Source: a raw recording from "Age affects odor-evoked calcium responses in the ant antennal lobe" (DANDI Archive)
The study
The authors image odour-evoked calcium in the antennal lobe of living clonal raider ants (Ooceraea biroi, clonal line B) to ask whether odour coding differs between two-week-old, nurse-like and two-month-old, forager-like workers. Ants receive five general odorants or two alarm pheromones, at 3% or 48% in paraffin oil, or the solvent alone.

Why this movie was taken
It is one recording of many, not chosen for what it shows. A 60-day-old worker is given 48% ethanol, a general odorant, triggered from 2.4 to 7.4 s; when odour reaches the antenna is not stated. GCaMP6s reports calcium in Orco-positive olfactory sensory axons in the glomeruli. Right antennal lobe, two-photon; up is lateral, right anterior. Top row: mean of 4 planes, 25-70 µm deep; bottom: 4 planes, 85-130 µm; glomeruli elsewhere are missed. Left: fluorescence, contrast set per row. Right: dF/F against the first 3 volumes (dark grey none, brighter a rise, black a fall). Forty volumes, 1.21 s apart, 0 to 47.18 s; 0.385 µm per pixel. Planes are aligned in x and y only: flicker or lobe-wide mottling can be depth movement, slow dimming can be bleaching.

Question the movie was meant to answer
Does calcium in this older ant's glomeruli change around the ethanol stimulus, and if so where, when and in which direction?

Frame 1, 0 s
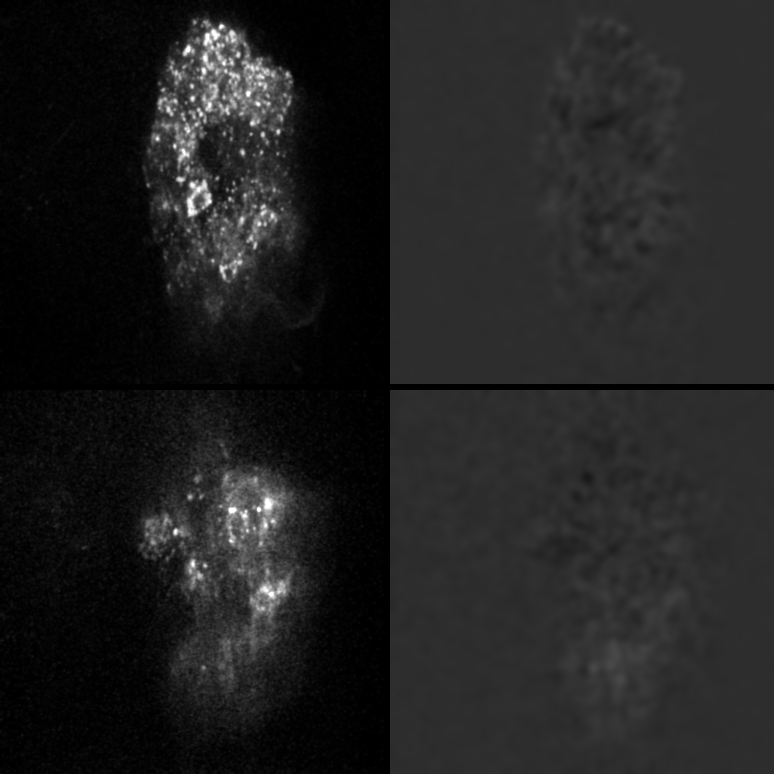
The system is the first relay of smell in an ant's brain. Olfactory sensory neurons in the antenna express odorant receptors that work with the co-receptor Orco, and they send axons into the antennal lobe. In insects generally, axons sharing a receptor converge on one glomerulus, where they contact projection neurons and local interneurons. Odorants that open the receptor channels drive spikes, and calcium enters the axon terminals and supports transmitter release. GCaMP6s reports that calcium in the sensory axons only, so the lobe's output neurons are silent here. Ethanol at 48% will test which glomeruli this forager-aged worker recruits.

For now the axons are at pre-stimulus rest. Their punctate terminals pack the lateral part of the shallow lobe and outline a ring-like glomerulus near its middle, probably because axons concentrate at its rim. Deeper, they form separate clusters, with fainter, streaky signal medially that may be fibres. This brightness reflects resting calcium, reporter level and axon density together, so it does not identify active glomeruli. The dF/F is weak mottling with a slight medial excess in the deep planes. Because this volume belongs to the baseline, that excess could be small depth movement, early bleaching or spontaneous activity, but it cannot be an ethanol response.

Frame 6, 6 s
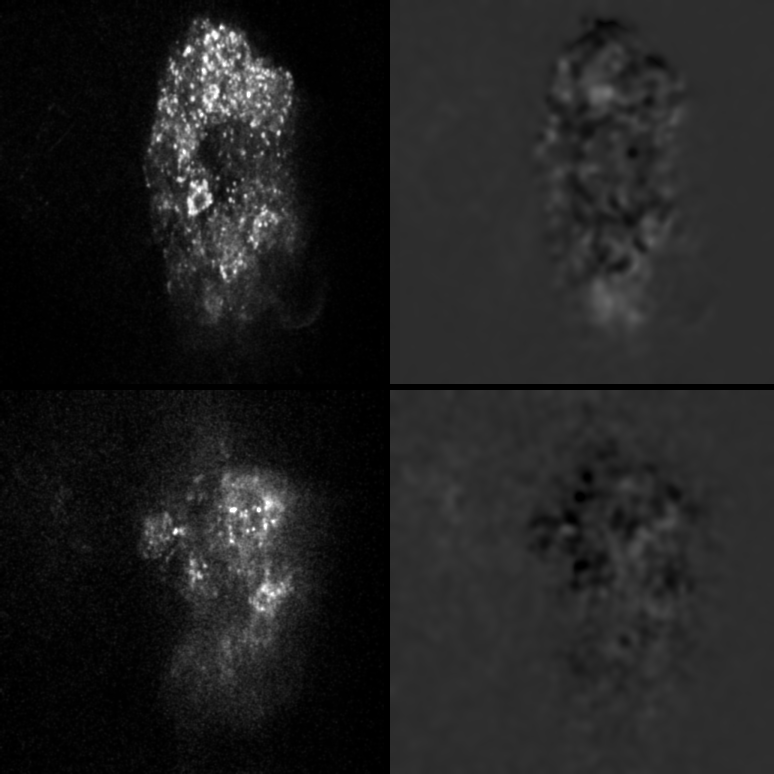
The sensory axons of one lateral glomerulus begin to respond, while the brain also shifts in depth. Through 5 s the axons stay near rest, with only faint mottling and slight dimming of the deep posterior clusters. At 6 s, still within the trigger window, a small ring of terminals in the lateral shallow lobe brightens as a whole by about 25% in one volume. That fits ethanol opening the receptors of one class of sensory neuron, so that spikes let calcium into its converged terminals. In a second ethanol recording from this ant the same glomerulus rises in the same volume, but in its alarm-pheromone recording, imaged at a slightly shifted position, it does not.

The rest of the change is probably movement. Rises and falls interleave at the scale of single terminals and deep posterior puncta fade, as if a different slice of axons had entered the planes. Muscle contraction or haemolymph pumping could move the brain this way, perhaps as a reaction to the odour. The medial tip also rises, by about 14%, but it brightened weakly at 1 s, before the trigger, which favours movement there. The already bright ring-like glomerulus near the middle barely changes. A genuine response should persist or decay smoothly in the same glomerulus once the mottling subsides.

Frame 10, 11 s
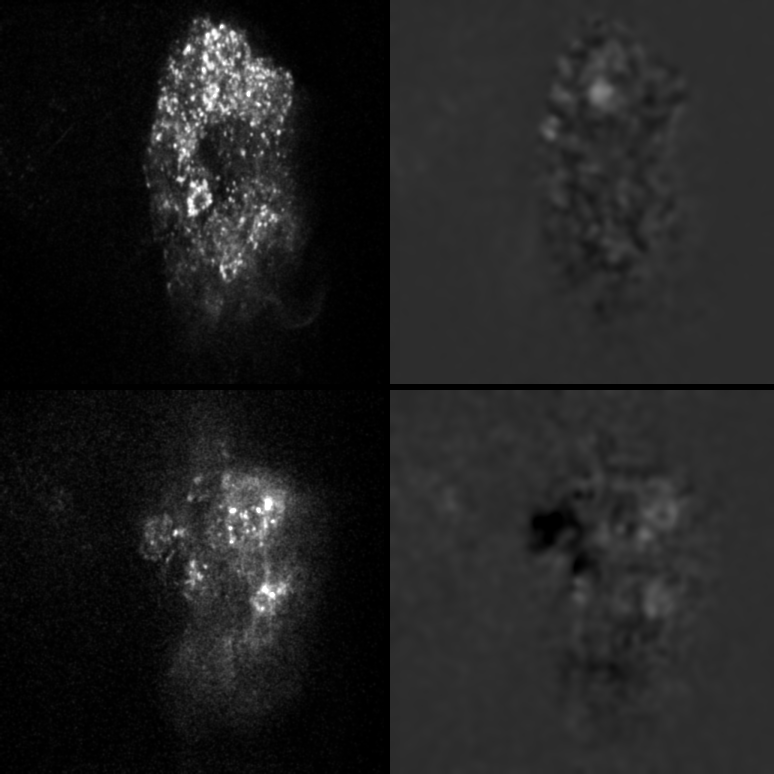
The axons of the lateral shallow glomerulus hold a sustained calcium rise that no longer follows the brain's movement. Their ring reaches about 40% above baseline at 7 to 8 s, when the lobe-wide mottling peaks, and is still about 35% up at 11 s, when the mottling has roughly halved. A depth shift should have relaxed with the rest of the lobe, so ethanol-driven firing of this axon class is the best explanation. The medial-tip rise collapses by 7 s, returns weakly and is gone by 11 s, so it was probably movement.

In the deep lobe, scattered posterior falls consolidate by 10 to 11 s into a drop of about 20% inside one posterior cluster, while two anterior clusters, one outlined as a ring, brighten by 10 to 15%. GABAergic inhibition of sensory terminals by local interneurons is known in flies [PMC4994068] and could lower calcium. However, the posterior region was dimming before 6 s, opposite changes at the two ends fit a tilt of the lobe, and this ant shows a similar posterior drop with an alarm pheromone. The anterior rises do not recur in its second ethanol recording. These deep changes are therefore not shown to be responses to ethanol.

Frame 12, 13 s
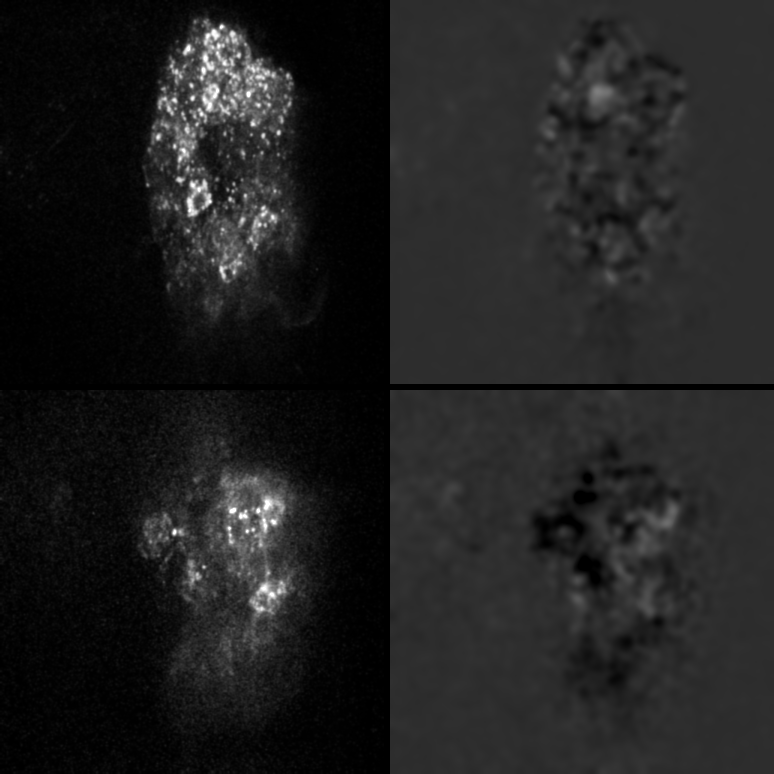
The lateral glomerulus stays active after the trigger has ended, while the deep lobe mostly reports another depth shift. The lateral ring is still about 32% above baseline at 13 s, nearly 6 s after the trigger, and has fallen only gradually from its peak. In mouse sensory neurons GCaMP6s signals decay with a time constant near 0.7 s [PMC5898788], so the reporter alone probably does not hold the signal up. More likely, odour lingers at the antenna or the axons keep firing. In carpenter ants, projection-neuron odour responses also took several seconds to return to baseline [PMC2841603].

The deep posterior cluster does not recover as a unit: axons in its anterior part return to near baseline while the rest stays about 19% low. Neighbouring puncta just lateral to it nearly vanish from the fluorescence, and those anteromedial to it dim. Inhibition of one receptor's axons should lower a whole glomerulus together, so losing separate terminals fits axons leaving the imaged planes better. The two anterior clusters also lose much of their rise, the more lateral one breaking from a ring into patches, and mottling returns to the shallow lobe.

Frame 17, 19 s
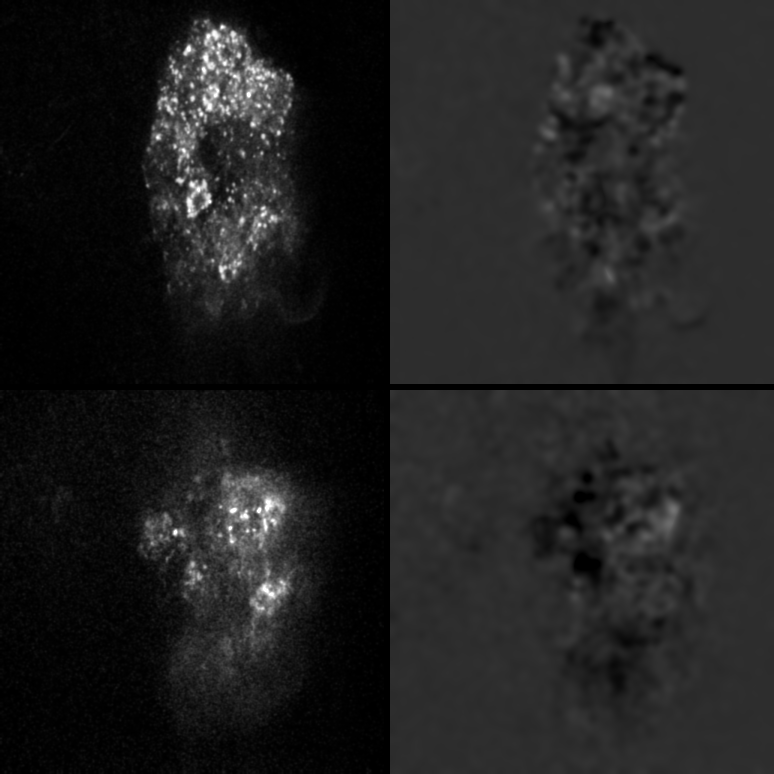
Calcium in the lateral glomerulus is decaying, as it should when odour clears and sensory firing falls. Its ring dims in small steps from about 31% above baseline at 15 s to about 21% at 19 s, roughly half its peak. The decline runs steadily through the quiet volumes at 15 to 17 s and the renewed mottling at 18 to 19 s. A depth shift would have jumped with the mottling, so slow calcium decay explains it better, although a slow drift could add a little.

The deep posterior axons do the opposite: their falls ease at 15 to 17 s and deepen again at 18 to 19 s as mottling returns. This tracking of movement weakens inhibition, although two small foci stay low throughout, perhaps terminals left out of plane. The more lateral anterior cluster keeps a rise of about 10% along its anterior edge in most of these volumes. Sustained calcium is possible, but a rise in only part of the cluster, missing from this ant's second ethanol recording, fits a residual tilt better.

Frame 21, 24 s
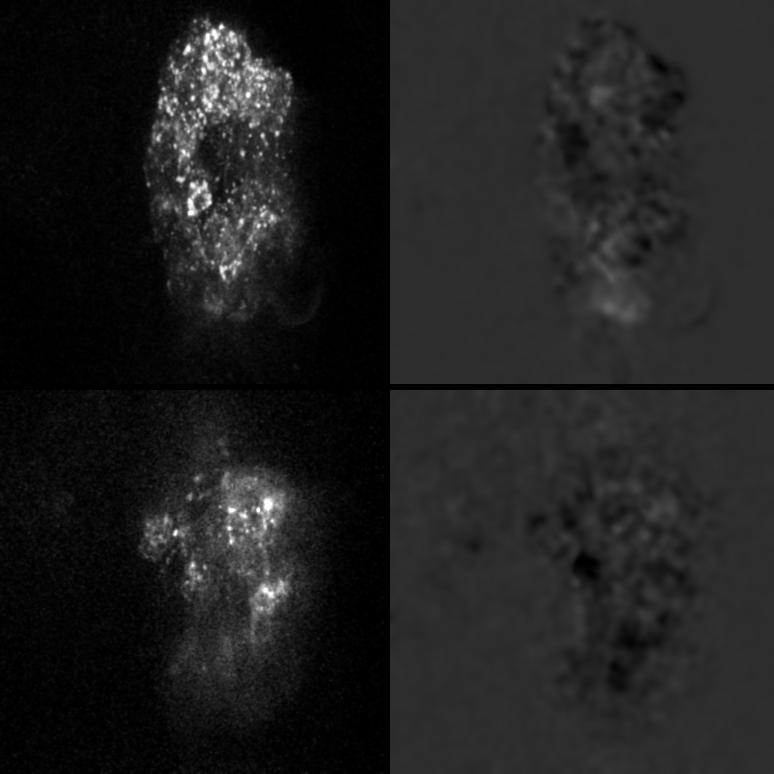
The axons at the medial tip of the shallow lobe brighten abruptly at 24 s, but this is probably not a delayed ethanol response. The tip was slightly below baseline at 23 s, and at 24 s small groups of terminals become clearer there. The same region rose at 1 s and 6 s, so terminals repeatedly entering the planes explain it best. A spontaneous burst of sensory firing remains possible.

In the deep lobe, the posterior falls and the anterior-edge rise of the more lateral cluster weaken together at 21 to 22 s, strengthen at 23 s and weaken at 24 s. That coupling favours tilt over sustained calcium in the anterior cluster. One focus medial to the posterior cluster stays low throughout, probably terminals left out of plane.

The lateral glomerulus continues its slow return. Its ring is still about 20% above baseline at 21 s, when the lobe is quiet, and about 14% at 24 s, far less than its peak near 40%. The gradual fall fits calcium being cleared from its axons, with perhaps a small depth offset added.

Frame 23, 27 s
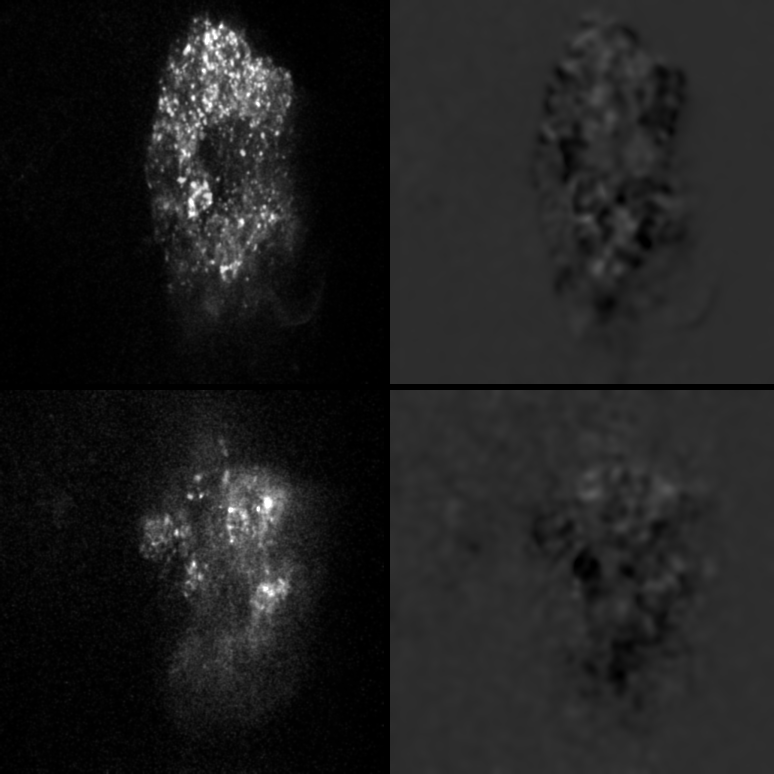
The brain is moving in depth again, and the medial-tip brightening now looks like displacement rather than a burst of sensory firing. Its axons drop from about 10% above baseline at 24 s to about 9% below it at 25 s and stay low at 27 s. At one volume every 1.2 s, GCaMP6s could lose much of a brief signal between volumes, but decay alone should not carry it below baseline. Terminals leaving the planes can do both.

The glomerulus near the middle supports this: its open ring of terminals closes into a partly filled outline at 27 s, as if cut at another level, while the deep medial fibres blur into haze. In the deep lobe, the more lateral anterior cluster now brightens at both corners of its lateral edge, so a simple anterior-posterior tilt is not enough. The focus medial to the posterior cluster stays low.

The lateral glomerulus has faded to about 8% above baseline by 27 s, now hard to separate from mottling, so most of its calcium rise has gone 20 s after the trigger ended. No new ethanol response is evident.

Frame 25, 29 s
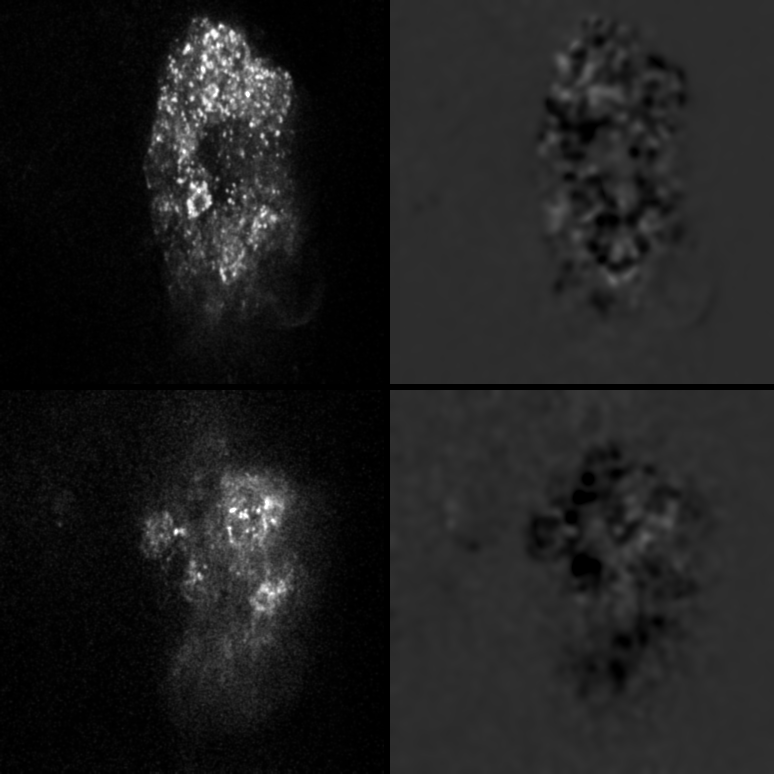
The brain jumps in depth again, and this shows how little movement alone changes the ethanol-responsive glomerulus. At 28 s the shallow lobe is fairly quiet, with the lateral ring about 11% above baseline. At 29 s strong mottling returns in a single volume, but the ring rises only to about 15%, and the brightening spreads sideways into an arc instead of staying compact. The early rise was nearly three times larger and centred on the ring itself. Renewed odour-driven firing is unlikely 22 s after the trigger ended, so this small increase is probably displacement laid over the fading calcium signal.

Other axons agree that the tissue moved. The glomerulus near the middle reopens into a clear ring, and terminals at the medial tip form adjacent dark and bright arcs, as displaced structures would. In the deep lobe, the posterior cluster falls further at 28 s; by 29 s the puncta just lateral and anterior to it nearly vanish, repeating their loss at 13 s. That reversible disappearance fits axons leaving the planes better than inhibition.

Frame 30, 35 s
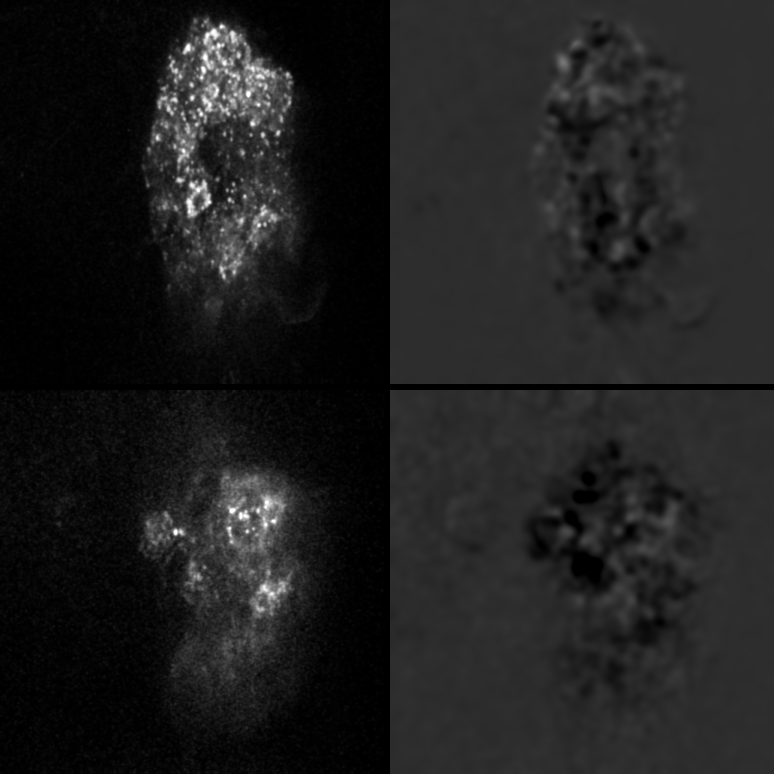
The brain is still moving, and no sensory axons show a new, odour-like calcium change. The medial-tip axons brighten at 31 s and more at 33 s, then drop below baseline by 34 s and stay low at 35 s. This repeats the rise and undershoot of 24 to 25 s. Calcium decay alone should not undershoot, so tissue briefly entering the planes remains the better explanation.

As the shallow mottling softens by 35 s, some changes persist. Dark patches remain around the medial terminals and posterior to the lateral ring, and the ring itself stays about 12% above baseline 28 s after the trigger ended. In the deep lobe, the puncta beside the posterior cluster have stayed low since 29 s, as does the focus medial to it. Falls and rises held together this long suggest that part of the displacement has become lasting, perhaps with bleaching, rather than sustained inhibition. The ring's small remainder could be the tail of its early calcium response, this offset, or both.

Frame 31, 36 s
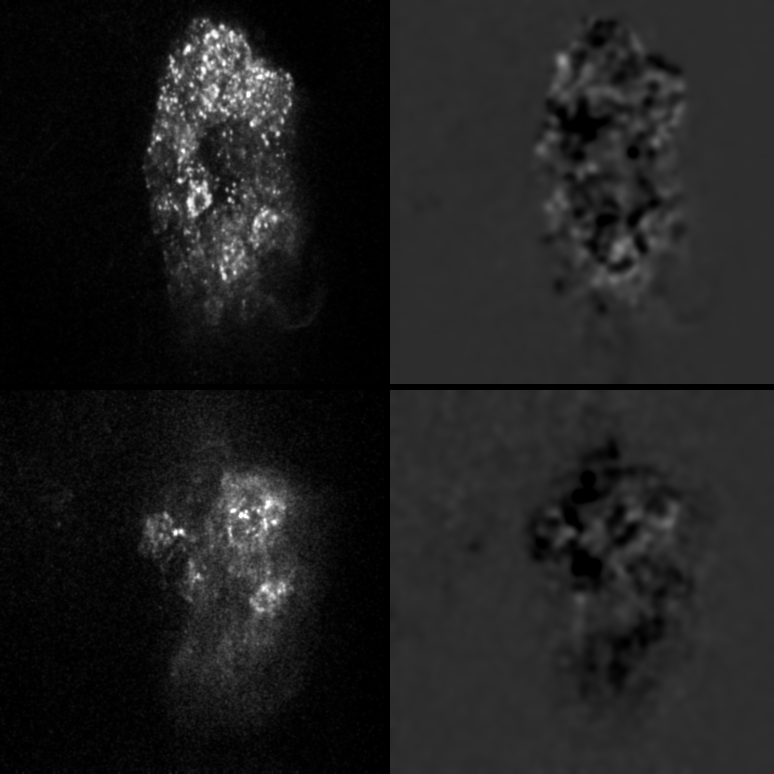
The brain shifts in depth again, and this shift serves as a control for the early ethanol response. Between 35 and 36 s, rises and falls intensify together across the shallow lobe in one volume, in much the same pattern as at 7 to 8 s. Then the lateral glomerulus stood about 40% above baseline; now, with the brain displaced in a similar way, it stands near 11%. Displacement therefore does not account for the early rise, which fits odour-driven calcium in those axons. No axons give a convincing new response now.

At the medial tip, faint terminals resolve into small outlines, while just lateral to them a raised core sits inside a darkened rim. In the anteromedial shallow lobe, scattered puncta reorganise into a curved outline. New shapes like these fit a different slice through the glomeruli better than synchronous firing. The low patch posterior to the lateral ring deepens and spreads with the mottling, as it did at 7 to 8 s, so terminals leaving the planes explain it better than inhibition. In the deep lobe, the more medial anterior cluster becomes compact as the fibres medial to it dim, while the low foci around the posterior cluster persist, so part of the offset, or bleaching, lasts.

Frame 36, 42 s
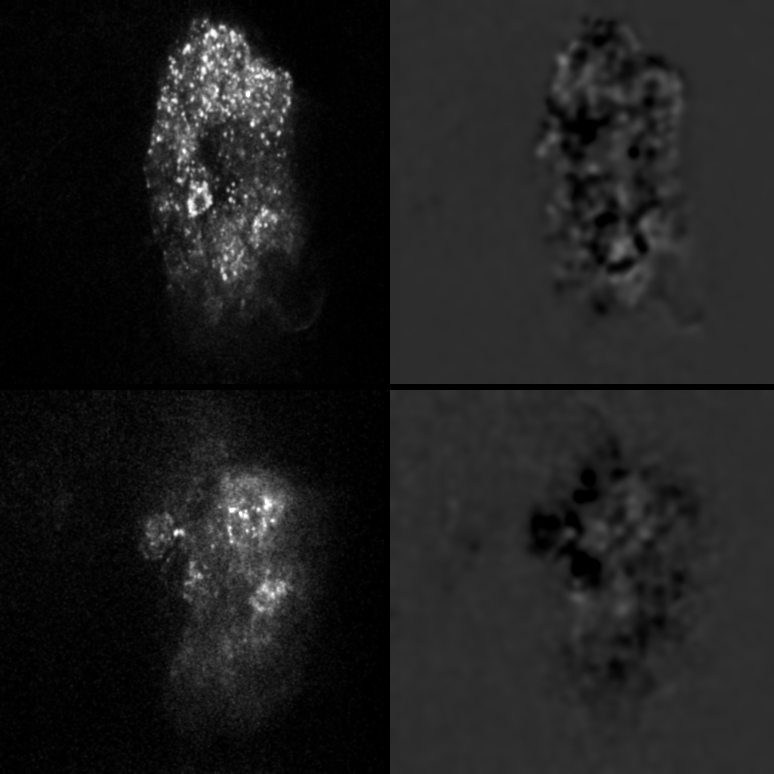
The brain keeps shifting between depths, while the lateral glomerulus finishes its return to rest. Its ring falls from about 9% above baseline at 39 to 40 s to about 3% by 42 s, although the mottling around it stays strong. That separation from movement again fits calcium that rose early and has now been cleared from those axons.

The medial-tip axons brighten weakly at 40 s and lose that rise by 41 s, another abrupt gain and loss like those at 24 to 25 s and 33 to 34 s, so displacement remains likely. In the shallow lobe, the raised core with its darkened rim persists whether the surrounding mottling is soft or strong, which fits a lasting displacement of terminals.

In the deep lobe, the posterior cluster drops at 41 s and stays low at 42 s, now including more of its interior. A broader fall like this fits inhibition better than the earlier rim-only loss, but it begins 34 s after the trigger ended and in the same volume as the medial-tip drop, so movement is more likely. The more lateral anterior cluster loses much of its edge rise by 42 s, so the two ends no longer change together. The tissue probably moves unevenly, with bleaching possibly adding to the lasting falls.

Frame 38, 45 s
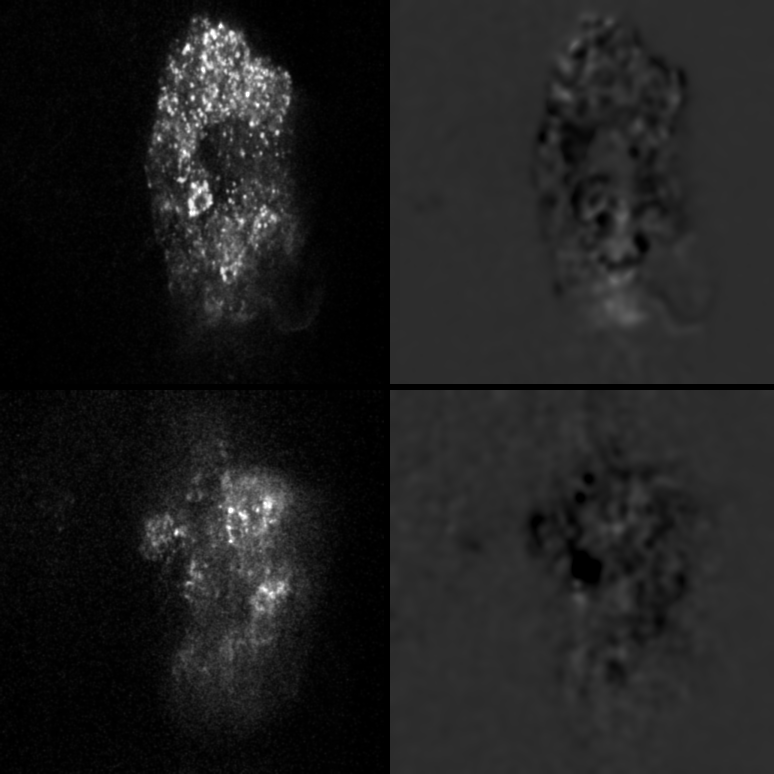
The brain shifts in depth once more, probably back toward its starting position, and this weakens the last hint of inhibition in the sensory axons. The deep posterior cluster stays low through 44 s, then its interior returns to about 8% below baseline by 45 s, leaving mainly its rim low. Release from inhibition could restore calcium quickly, but the distant medial-tip axons brighten in that same volume, just as both regions fell together at 41 s. Faint new outlines of terminals also appear at the medial tip, so axons re-entering the planes explain the paired changes better than firing.

The shallow mottling softens at 45 s. The low patch in the posterior shallow lobe and the dark rim around the raised core weaken with it, so much of their contrast came from displacement rather than bleaching. The focus medial to the posterior cluster stays low, so some offset or bleaching probably remains. The lateral ring is slightly below baseline, so the axons that rose around the ethanol stimulus are back at rest 38 s after the trigger ended.

